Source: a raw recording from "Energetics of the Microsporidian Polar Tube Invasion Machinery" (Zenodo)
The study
The authors film live spores of the microsporidian Anncaliia algerae in a polar tube firing (germination) assay, in media thickened with 0, 0.5, 1, 2, 3 or 4% methylcellulose, which raises viscosity; 0% is the control. The polar tube is the parasite's invasion apparatus.

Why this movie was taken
It is one of many recordings, catalogued as spore 6 of the 1% condition. It is a single greyscale transmitted-light channel (exact contrast method uncertain) with no fluorescent marker: brightness reflects refraction and focus, not a label. There are 211 frames, 7.59 ms apart (about 132 per second), from 0 to 1.59 s. The field is 65.9 by 19.8 µm, at 0.0762 µm per displayed pixel after 2x enlargement. Time 0 is only the clip start; the germination trigger, its timing and the temperature are unknown. The authors cropped the clip in space and time around one spore, so other spores and their tubes may be in view and events outside the crop are lost. All frames are kept, with light smoothing and a fixed nonlinear contrast curve that boosts faint detail, so grey levels are not linear. No scale bar or clock is printed.

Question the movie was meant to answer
How does polar tube firing proceed in medium of this viscosity, for comparison with the other methylcellulose concentrations?

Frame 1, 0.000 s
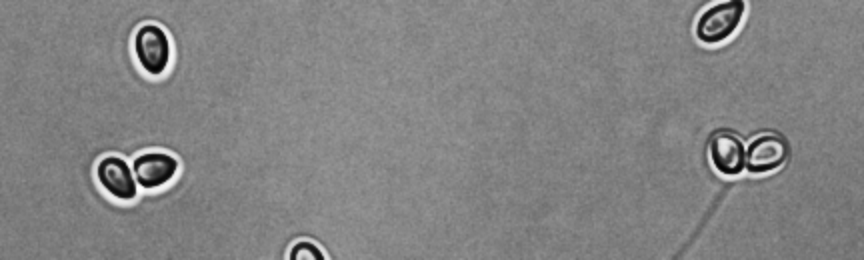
Each oval body, about 4 µm long, is an *Anncaliia algerae* spore: a dormant parasite cell in a rigid wall of protein and chitin. From other work, the spore holds an infectious sporoplasm with its nuclei, a posterior vacuole, and a long polar tube coiled beneath the wall and anchored at the anterior end. On germination, pressure is thought to build, probably by osmotic water uptake. The tube then bursts through the thin apical wall and extends, probably by turning inside out, to many times the spore's length within about a second or two, and the sporoplasm is squeezed through it toward a host cell. Methylcellulose raises the drag around the growing tube, so the experiment asks how far the spore's stored energy can still drive firing.

Most spores here are probably still ungerminated, with intact, strongly refractile outlines and no tube. The touching pair on the right differs: a thin, straight filament, most likely a polar tube, runs from beside it for at least 7 µm and out of the crop. At least one tube has therefore probably already fired or is firing. The left spore of that pair is the likely source, since its interior is unevenly bright, as if its contents have been rearranged, but overlap or focus could mislead. One frame cannot show whether the tube is still growing.

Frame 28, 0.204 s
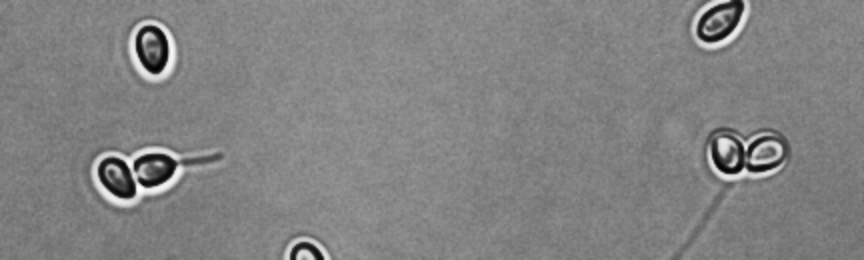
The right-hand spore of the left pair has germinated: its polar tube breaks out through the pointed end, which marks that end as the anterior, where the wall is thinnest. The spore looks unchanged through 0.068 s, then a stub shows at 0.106 s. The tube reaches about 1.2 µm by 0.136 s and 3.5 µm by 0.204 s. Its tip speeds up from roughly 20 to 35 µm/s, so drag in the methylcellulose has not yet checked it.

Pressure inside the spore is probably driving the tube to turn inside out, adding new length at the tip while the part already out stays in place. The nearly straight shaft fits this but does not prove it. The wall keeps its shape and the spore barely moves, so any pressure rise happens without obvious swelling. Most contents probably remain inside, because the interior still looks dense.

The filament by the other pair does not visibly change, so it is probably a tube fired earlier, though growth beyond the crop would be missed.

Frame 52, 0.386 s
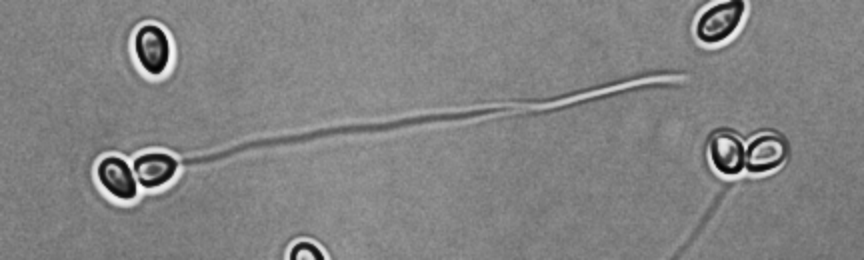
The germinated spore is now in the fast phase of firing. Its polar tube grows from about 3.5 to at least 39 µm, roughly ten spore lengths, in 0.18 s. The tip speeds up from about 60 to roughly 400 µm/s near 0.36 s, then starts to ease, to about 300 µm/s. Drag in the methylcellulose does not prevent this acceleration. Rising pressure, or easier uncoiling inside the spore, could drive it.

Inside the spore, dark streaks, possibly remaining tube coils or folded membrane, show between about 0.24 and 0.33 s. From about 0.35 s, with about 25 µm of tube out, the interior brightens quickly around a shrinking grey core. In other work sporoplasm starts moving into the tube at about half extension (PMC10381864), so tube and cargo are probably both leaving. The wall has not collapsed and no sporoplasm has visibly emerged.

Bends in the proximal shaft stay where the tip laid them down and only flatten slightly, which strengthens the case for eversion at the tip: if the whole tube were sliding forward, its bends would travel with it. Eversion would also limit drag, since the laid-down shaft hardly moves. The distal tube switches contrast, probably by tilting out of focus, so its length and peak speed are less certain.

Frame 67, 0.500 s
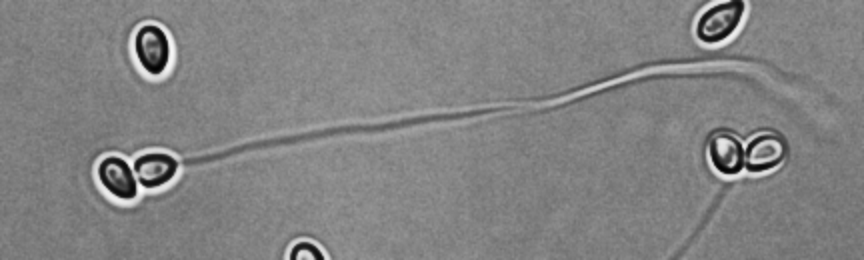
The polar tube is still lengthening, but its visible advance has passed its fastest phase. It adds about 13 µm in 0.114 s, reaching roughly 52 µm in projection. From about 300 µm/s earlier, the tip falls to about 200 µm/s at the start of this interval and then unevenly to below 100 µm/s by the end. Falling pressure, less tube left to evert, or growing resistance to moving material through the tube could each slow it. However, the tip also becomes faint and blurred, probably by tilting out of focus, so part of the slowing may be foreshortening.

Meanwhile the spore is clearing: its rear half brightens strongly, and the grey core condenses into a compact dark body, under 1 µm wide, near the anterior end where the tube leaves. The sporoplasm is probably moving forward into the tube, and the dark body may be material, perhaps nuclei, still waiting at the exit. The wall keeps its shape, and no sporoplasm is visible at the tip.

The proximal bends stay put, which still favours eversion at the tip. The distal shaft, though, swings sideways by nearly 1 µm and its newest curve shifts forward; it may be flexing as the tip pushes against the viscous medium.

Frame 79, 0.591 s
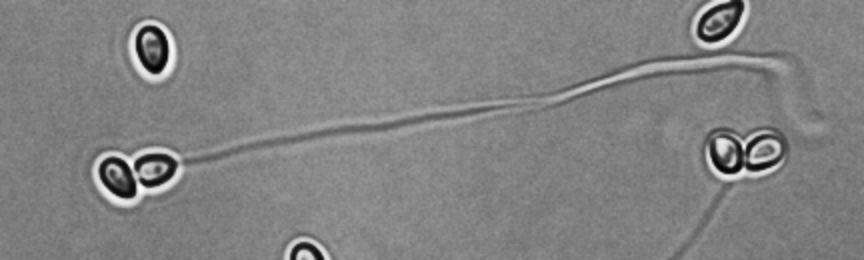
The polar tube's visible advance has nearly stalled, and its distal part is now buckling. The tip stays within about 1 µm of where it was, even drawing back slightly at the end. The shaft behind it pushes forward, so the gentle distal curve moves roughly 3 µm and tightens into a near right-angle bend with a small hook. Projected length rises only by a micrometre or two, to about 55 µm, although out-of-focus growth would be missed.

The tip is probably held by viscous drag, or perhaps by the glass surface, while residual pressure or straightening of the shaft pushes from behind. The mid-shaft bend also creeps forward by under 1 µm, so some sliding or straightening accompanies the eversion proposed earlier. Because the distal segment is faint and tilted, rotation in depth could exaggerate the fold.

The spore's wall still holds its shape, and no sporoplasm is visible at the tip, so cargo delivery cannot yet be confirmed.

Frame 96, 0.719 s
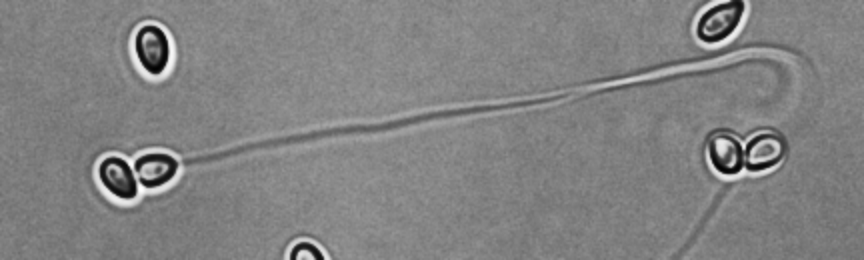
The polar tube has stopped reaching outward and is relaxing into a hook. Its tip swings about 5 µm back toward the firing spore, mostly within the first 60 ms, and the right-angled distal segment then rounds into a smooth curve that tightens more slowly. Such free movement argues against the tip being anchored to the glass, one possibility raised earlier; viscous drag alone could have held it briefly.

Meanwhile the mid-shaft bend flattens and shifts forward by 2–3 µm, and the distal bend moves outward by roughly 1.5 µm. The shaft is probably straightening and feeding slack into the hook, driven by stored elastic strain or residual pressure. Late eversion could also contribute, but visible length shows no clear gain, and the faint, out-of-focus tip makes that uncertain.

The spore's wall and interior do not visibly change. A pale spot at the tip at 0.613 s is transient and probably reflects defocus, so sporoplasm exit remains unconfirmed.

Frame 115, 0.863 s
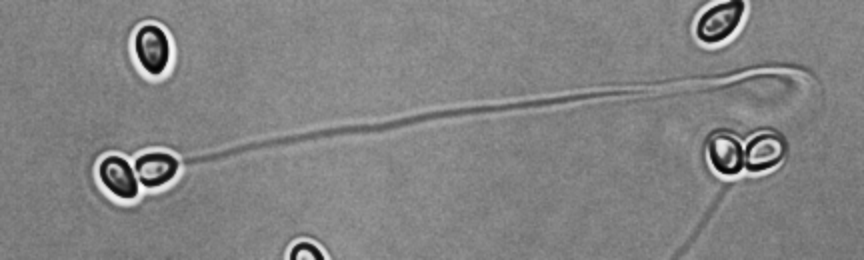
The polar tube has finished its forward reach and is slowly settling sideways. Its distal arch drifts about 1.5 µm toward the neighbouring spore pair, at roughly 10 µm/s, far below the firing speed, and its outer edge advances by at most about 1 µm. The recurved limb stays nearly in place, so the hook flattens from about 4 to 2–2.5 µm across, toward a hairpin. In other microsporidia a tube holds its full length while sporoplasm passes through it, and shortens only after cargo emerges (PMC10931468), so this still period may be hidden transport rather than the end of firing.

The shaft also appears to level out in depth: its contrast switch moves roughly 4–5 µm distally, so more of it now matches the near-spore shaft. Stored bending strain relaxing against viscous drag probably explains the straightening shaft. Simple elastic recoil should open the hook, however, so its narrowing suggests intrinsic curvature, a continued slight push from behind, or rotation in depth.

No clear new length appears, although the tip is too faint to exclude some. The spore wall and proximal shaft are unchanged, the dark body stays near the spore's anterior end, and sporoplasm exit remains unconfirmed.

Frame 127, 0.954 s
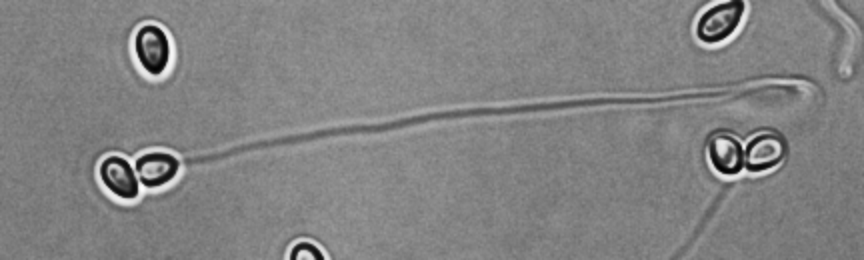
A second polar tube fires into view beside the first tube's hook, from a spore outside the crop. Its tip enters by 0.893 s and advances about 1.7 µm, then 1 µm, in successive 15 ms steps, slowing from roughly 110 to 65 µm/s. By 0.939 s it stops reaching forward. Its end kinks and swings outward, then back by about 1 µm, while the shaft behind bows outward. This resembles the first tube's late stall and buckling, so continued push against viscous drag is probably the shared cause, though the new tube's age and full length are unknown.

At 0.954 s its tip looks rounded and pale, about 1 µm across. That could be sporoplasm starting to emerge, or just a tip turned end-on.

The first tube adds no clear length. Its distal arch keeps drifting about 1 µm toward the spore pair at roughly 10 µm/s, and its contrast switch moves farther distally, consistent with slow relaxation and levelling.

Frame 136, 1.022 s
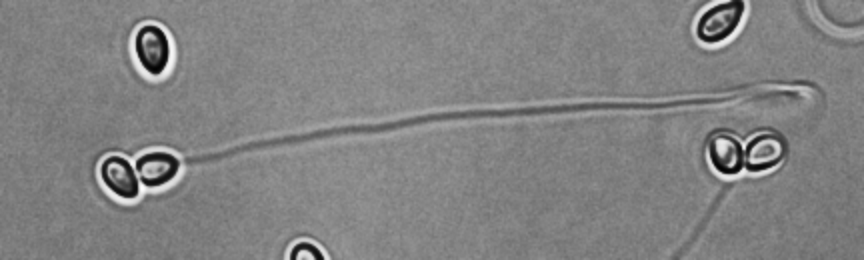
The second polar tube is still being driven or strained after its apparent stall. By 0.969 s its bend sharpens and pushes outward while its end fades, probably by tilting out of focus, and by 0.977 s the end can no longer be followed. The remaining shaft then becomes a smooth U-shaped arc by 0.999 s, with both limbs running out of view. Its near limb bows about 2 µm sideways in total, mostly in the first 30 ms. Continued feeding from behind against a drag-limited tip could fold the shaft this way, though elastic strain or rotation in depth could contribute.

The rounded tip seen at 0.954 s does not grow into a visible droplet before it is lost, so it gives no confirmation of sporoplasm exit.

The first tube shows no clear new length. Its distal arch drifts only about 0.4 µm farther toward the spore pair, now near 6 µm/s, and its hook keeps its shape. In its spore, the compact dark body near the anterior end loses definition. That may be more contents passing into the tube, so transport may be continuing while the tube looks idle, although a small change of focus could also blur it. The spore wall keeps its shape.

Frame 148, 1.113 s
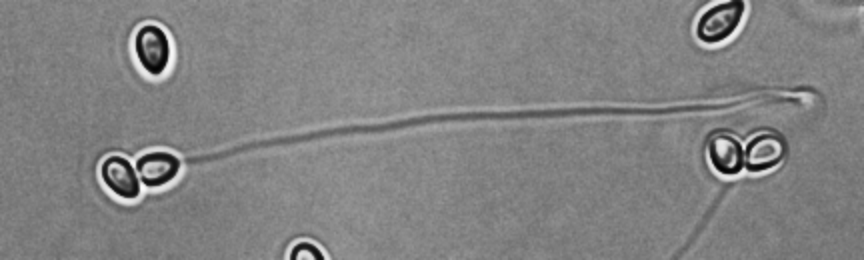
The first polar tube shows no new firing and keeps drifting slowly. Its distal arch and the shaft just behind it move about 0.4–0.5 µm toward the spore pair, at roughly 5 µm/s, close to the previous interval's pace, while the proximal shaft stays put. Stored bending strain dissipating against viscous drag would explain this, although weak flow or residual push cannot be excluded. The contrast switch moves about another micrometre distally, consistent with the shaft continuing to level in depth.

The hook makes no clear forward gain, but the bend at its end gathers into a more compact bright spot, under 1 µm wide. Overlap of the two limbs or refocusing probably causes this; without an expanding droplet, it does not show sporoplasm emerging.

The second tube's arc pulls back by roughly 1.5 µm, at a fairly even pace, and blurs until only a faint trace remains. It is probably swinging or tilting away as strain is released, since nothing shows the tube being retracted into its spore. The germinated spore keeps its shape and has crept only about 0.3 µm toward the tube since firing began, while isolated spores nearby stay put, so the shaft may carry slight tension.

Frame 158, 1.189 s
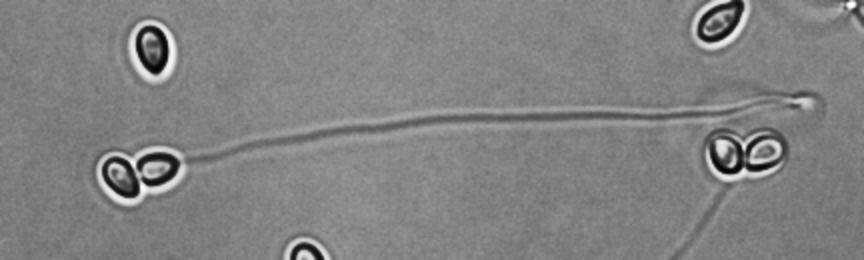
The first polar tube is no longer visibly firing, but its shaft keeps moving sideways. The distal half and hook shift together about 0.4 µm toward the spore pair, near 5 µm/s, while the proximal end stays held at its spore. This pace has hardly fallen over the last three intervals; slow elastic relaxation against drag still fits, but such a steady drift makes weak flow possible.

The hook's free limb is also turning in depth. Earlier it curved back on the spore-pair side of the shaft; now a faint, defocused arc runs back from the bend on the opposite side, so the free end appears to have swung past the shaft at another depth. The compact bright spot is therefore more likely the hook's bend seen steeply than the true tip. It travels with the tube without swelling, so sporoplasm exit is still not shown.

Near where the second tube faded, a sharply focused filament swings in from beyond the crop after about 1.10 s. Its bright end, under 1 µm wide, moves inward by roughly 0.6 µm in 15 ms, then slows by 1.189 s. It meets the second tube's faint arc, so it is probably part of that tube tilting back into focus, though another tube is possible. The bright end could be a bend, an end-on tip or a small bead of cargo.

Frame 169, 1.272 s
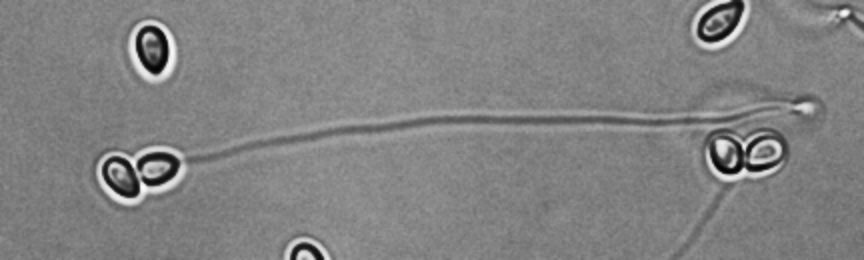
The first polar tube shows no sign of renewed firing, and its shape still changes only slowly. Its hook and distal shaft drift another 0.3–0.4 µm toward the spore pair, again near 5 µm/s, while movement shrinks to almost nothing near the germinated spore, where the tube is anchored. Elastic relaxation against viscous drag or weak flow could produce this steady pace. The tube fired earlier beside the spore pair does not shift, but it may be held by its spore or the glass, so it does not exclude flow.

The sharp part of the hook's returning limb tucks closer behind the bright bend, while its out-of-focus remainder shows more clearly as a faint arc on the side away from the spore pair, so the fold is still rotating in depth. The bright spot becomes slightly more rounded without clearly enlarging, so sporoplasm delivery remains unconfirmed.

The neighbouring filament's bright end moves inward by about 0.8 µm, near 10 µm/s. A sharp limb and a fainter one appear to meet there, which makes a bend in the second tube somewhat likelier than a free tip or emerging cargo.

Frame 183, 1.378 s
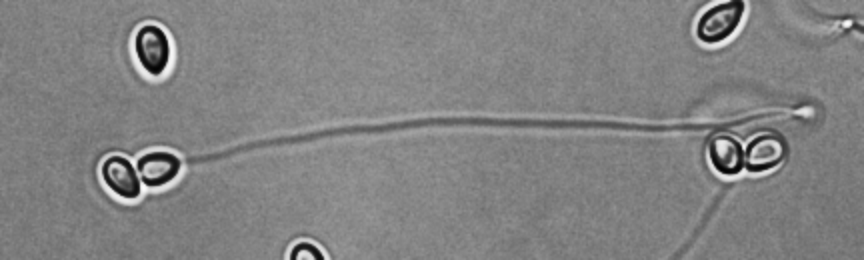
The first polar tube shows no renewed eversion and keeps settling, now slightly more slowly. Its hook and distal shaft move about 0.3–0.4 µm toward the spore pair, near 3–4 µm/s rather than the earlier 5 µm/s. The mid-shaft moves less, and the end held by the germinated spore stays still. The slight slowing fits elastic strain running down against viscous drag. However, the second tube's bright end also moves the same way by about 0.7 µm, so weak flow remains possible. Cargo passage through the outwardly quiet tube would not be visible here.

The bright bend stays about 1 µm wide and becomes more evenly tapered without swelling, so sporoplasm exit is still unconfirmed. The faint arc running back from it broadens and ends in a pale, defocused patch about 8 µm behind the bend, which may mark the true tip. In the second tube, a blurred curved limb meets the sharp one at the bright end, again favouring a bend over a free tip.

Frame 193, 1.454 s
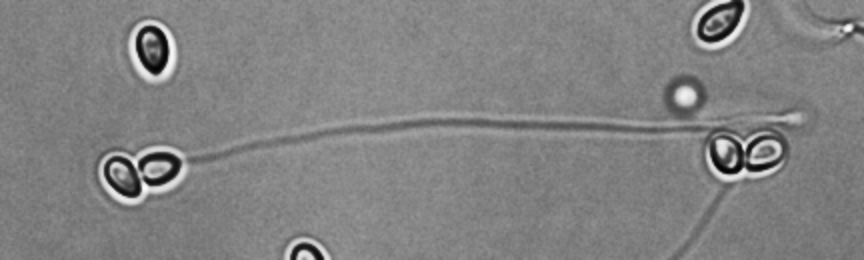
The first polar tube now appears to be delivering its cargo. A round droplet is absent at 1.423 s and faintly present at 1.431 s, exactly where the faint recurved limb ends. It sharpens and brightens over the next 20 ms, with a core of about 1.7 µm, and is probably sporoplasm leaving the true tip, about 1.3 s after the tube first emerged. Some of its apparent growth may be refocusing, and a particle drifting in from another depth is less likely but possible. In another microsporidian, sporoplasm becomes spherical as it emerges (PMC10931468).

The limb's end lies about 9–10 µm back from the hook's bright bend, so the tube is near 60 µm in projection. Cargo was therefore probably travelling through the tube while its length stood still.

As the droplet appears, the bend draws back almost 1 µm and fades, and the distal shaft flattens toward the spore pair. By the end of the interval the shaft nearest the spore also begins to lose contrast. Pressure release, or the last of the cargo leaving the spore end, could cause these changes. The germinated spore keeps its shape and only begins to creep toward its tube.

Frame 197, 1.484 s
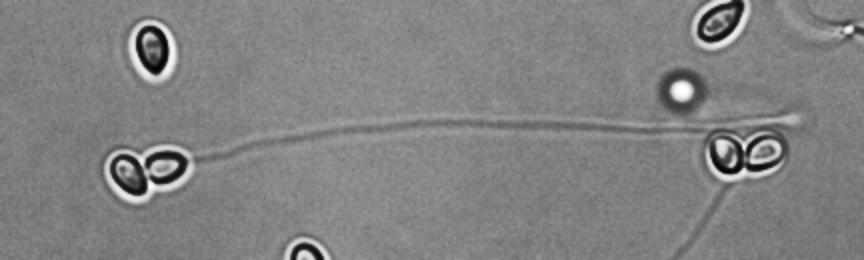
The first polar tube is probably emptying and starting to shorten. A front of contrast loss runs along the shaft from near the spore almost to the hook in about 30 ms, close to 0.8 mm/s, and leaves the tube with about half its earlier contrast. Other spores do not change and the shaft hardly moves sideways, so a focus shift is unlikely. The front is probably the trailing end of the sporoplasm passing, or the tube narrowing as pressure falls from the spore end.

The germinated spore and its attached neighbour move together about 0.5 µm toward the tube, speeding up from about 10 to over 20 µm/s, while other spores stay put, so stage drift is not the cause. In *A. algerae*, tubes shorten rapidly once sporoplasm is released (PMC10468886). Lost internal pressure and elastic recoil could pull the spore against a drag-held shaft, although the kinked shaft near the spore does not straighten as simple pulling would predict.

The droplet moves about 0.4–0.5 µm away from the shaft. Its core stays near 1.7 µm but brightens inside a widening dark rim, so it may still be filling, although refocusing could do the same. It is still probably sporoplasm, though no continuous link to the tip can be seen.

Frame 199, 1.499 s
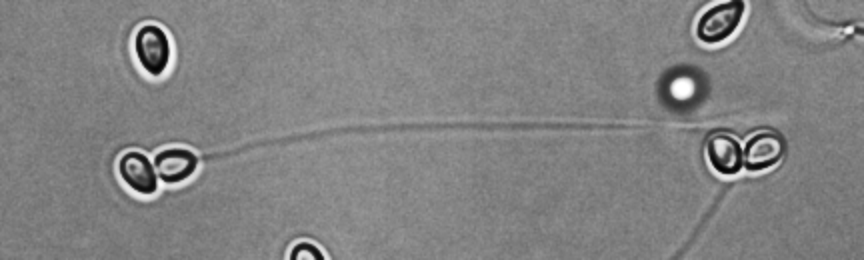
The first polar tube's shortening phase has sped up as its emptying reaches the far end. The germinated spore, with its attached neighbour, now moves about 0.7 µm along the tube's axis in 15 ms, near 50 µm/s, up from about 20 µm/s, while spores elsewhere barely move. The contrast loss arrives at the hook by 1.491 s: the far bend nearly vanishes and may retreat by up to 1 µm. Its timing fits cargo leaving the last stretch of tube, though tilt out of focus could add to it.

The shaft's broad arch flattens by about 0.2–0.3 µm and the kink near the spore softens. This weakens my earlier objection to simple pulling: a tube under tension would straighten as it draws in a spore that is evidently free to slide. Elastic recoil after pressure is lost through the open tip is probably the driver, although shape change in depth could contribute.

The droplet drifts about 0.2 µm farther from the shaft. Its core reaches only about 1.8 µm, but its dark rim widens by nearly 0.5 µm, so the last of the discharge may be joining it. It remains probable sporoplasm, without a visible link to the tip. The spore's wall keeps its shape.

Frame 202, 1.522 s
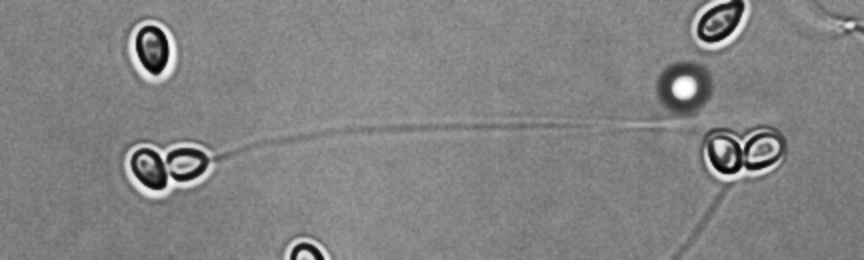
The first polar tube keeps shortening, but its pull on the germinated spore is no longer speeding up. The spore and its attached neighbour slide another 0.9 µm or so along the tube's axis, in nearly equal steps near 40 µm/s, while other spores stay put. That makes about 2 µm of travel since the droplet appeared. A nearly steady speed suggests tension in the tube is balanced by drag from the medium and glass. Elastic recoil after pressure release remains the likeliest source.

The far bend fades into the background, and the shaft's contrast switch moves back toward the spore by roughly 3 µm, reversing its earlier drift. The distal shaft is therefore probably tilting as it draws in, so the amount of retreat there cannot be measured.

The droplet neither grows nor follows the shortening tube, consistent with released sporoplasm, though its link to the tip remains unseen. The second tube's bright bend moves outward by about 0.4 µm, opposite to its earlier drift, possibly beginning its own recoil.

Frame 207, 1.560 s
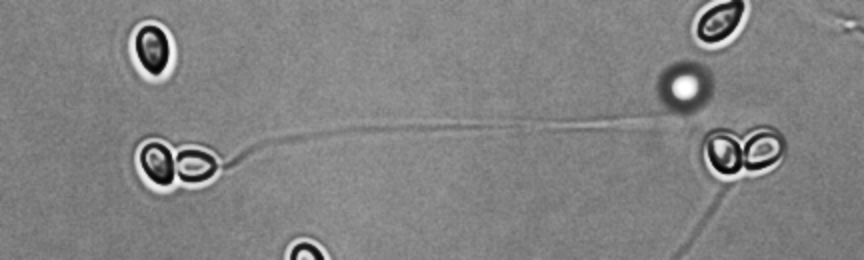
The first tube's shortening phase is running down. The germinated spore and its attached neighbour move about another 0.7 µm along the tube axis, but their speed falls from roughly 30 µm/s to 10 µm/s or less by the last steps. The force moving them is therefore fading, probably as recoil strain is spent against drag.

The pair also rotates: the anterior end swings about 0.5 µm toward the concave side of the shaft's arch and the attached spore swings the opposite way. The shaft beside the spore steepens into a sharper bend while the arch beyond it barely moves. Continued pulling should straighten this stretch, so my tension-only account now looks incomplete. The spore may be coasting into slack, or the tube may be recovering a bent shape and twisting the pair.

The contrast switch retreats another 5–6 µm and the distal shaft shifts about 0.4 µm toward the droplet, probably tilting further. The droplet, probably sporoplasm, neither moves nor grows, and the spore wall keeps its shape.

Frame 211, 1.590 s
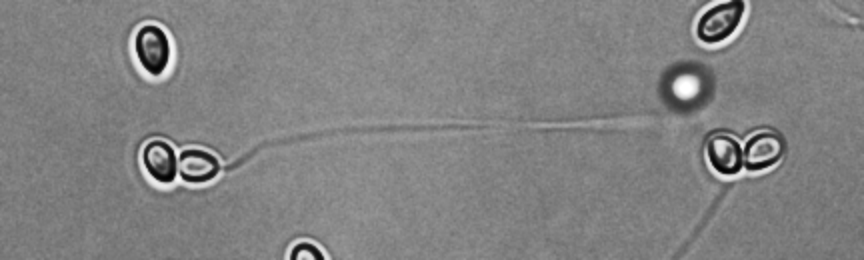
The first tube's shortening phase has nearly run out. The germinated spore and its attached neighbour advance only about 0.2–0.3 µm, near 8 µm/s, and their rotation continues but is now barely measurable. The anterior end swings slightly further toward the concave side while the shaft's bend beside it sharpens a little, again suggesting slack or bending recovery rather than pure tension. Remaining elastic strain is probably almost balanced by drag.

The distal shaft still tilts or draws in: its contrast switch retreats about 2 µm and its far end fades by a similar length near the droplet. The droplet stays essentially in place and does not grow, so discharge appears over, although its identity as sporoplasm and its link to the tip remain unproven. The second tube's bright bend moves outward by roughly 0.5 µm, continuing its reversed drift.

In this 1% medium, therefore, one spore fired a tube of about 60 µm and probably released cargo about 1.3 s after emergence, with its wall keeping its shape. Viscosity effects need the other conditions for comparison.

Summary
A microsporidian spore stores a coiled polar tube and, on germination, fires it out, probably by pressure-driven eversion, to carry its sporoplasm toward a host. Here the right-hand spore of the left pair germinated between 0.068 and 0.106 s. Its tube accelerated to roughly 400 µm/s near 0.36 s, slowed by 0.500 s and stalled near 55 µm at about 0.59 s. Proximal bends stayed where they were laid down, which favours growth at the tip. From about 0.35 s the spore's interior cleared, leaving a dark body near the exit that faded after about 1 s, so cargo probably entered the tube during extension. The distal tube buckled into a hook, and the shaft drifted sideways for about 0.8 s while cargo was probably in transit. A round droplet, probably sporoplasm, appeared at the faint end of the hook between 1.423 and 1.431 s. A front of contrast loss then swept the shaft from spore to hook (about 1.455–1.491 s), and the spore and its attached neighbour slid about 3 µm along the tube, fastest near 1.5 s and almost stopped by 1.590 s. The spore wall kept its shape. A second tube, from outside the crop, also stalled and folded.

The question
The movie answers partly. In 1% methylcellulose, firing ran from emergence (0.068–0.106 s) through fast extension (0.204–0.386 s), slowing (0.500 s) and stall with buckling (0.591–0.719 s) to probable cargo release (1.423–1.431 s) and shortening (1.484–1.590 s). This matches the extension, static and shortening phases described in other work (PMC10931468). Extension took about 0.5 s and reached 55–60 µm in projection, so this viscosity did not block firing. In one 0% clip from the same dataset the order was the same, with extension in about 0.25–0.3 s and a droplet about 0.7 s after emergence, against 1.3 s here. One spore per condition cannot show that viscosity caused the difference; that needs many spores. True length and late speeds are uncertain because the distal tube tilted out of focus.

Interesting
1. The droplet appeared about 0.8 s after visible extension stopped, although the spore's interior began to clear when the tube was about half out. Cargo transit, or opening of the tip, may be a separate, slower step than eversion. Confidence is moderate, because an out-of-focus tip could hide earlier release. Labelled nuclei or cytoplasm, filmed in several focal planes, would time the transit.

2. Within about 60 ms of the droplet's appearance, the shaft lost half its contrast in a wave travelling away from the spore at about 0.8 mm/s, and the spore pair was drawn about 3 µm along the tube, then rotated. The wave and the movement are clear, since other spores stayed put. That the wave is the trailing end of cargo, or the tube narrowing, and that elastic recoil pulls the spore, are guesses. Labelled cytoplasm would separate emptying from narrowing, and laser-cutting a loaded tube would test whether pressure loss alone causes recoil.

3. Proximal bends stayed fixed during extension, yet after the stall the shaft fed forward into a buckling hook. The tube may be pushed from behind once its tip stops everting. Confidence is low to moderate, given possible rotation in depth. Three-dimensional imaging of tubes with surface marks would distinguish sliding, straightening and eversion.

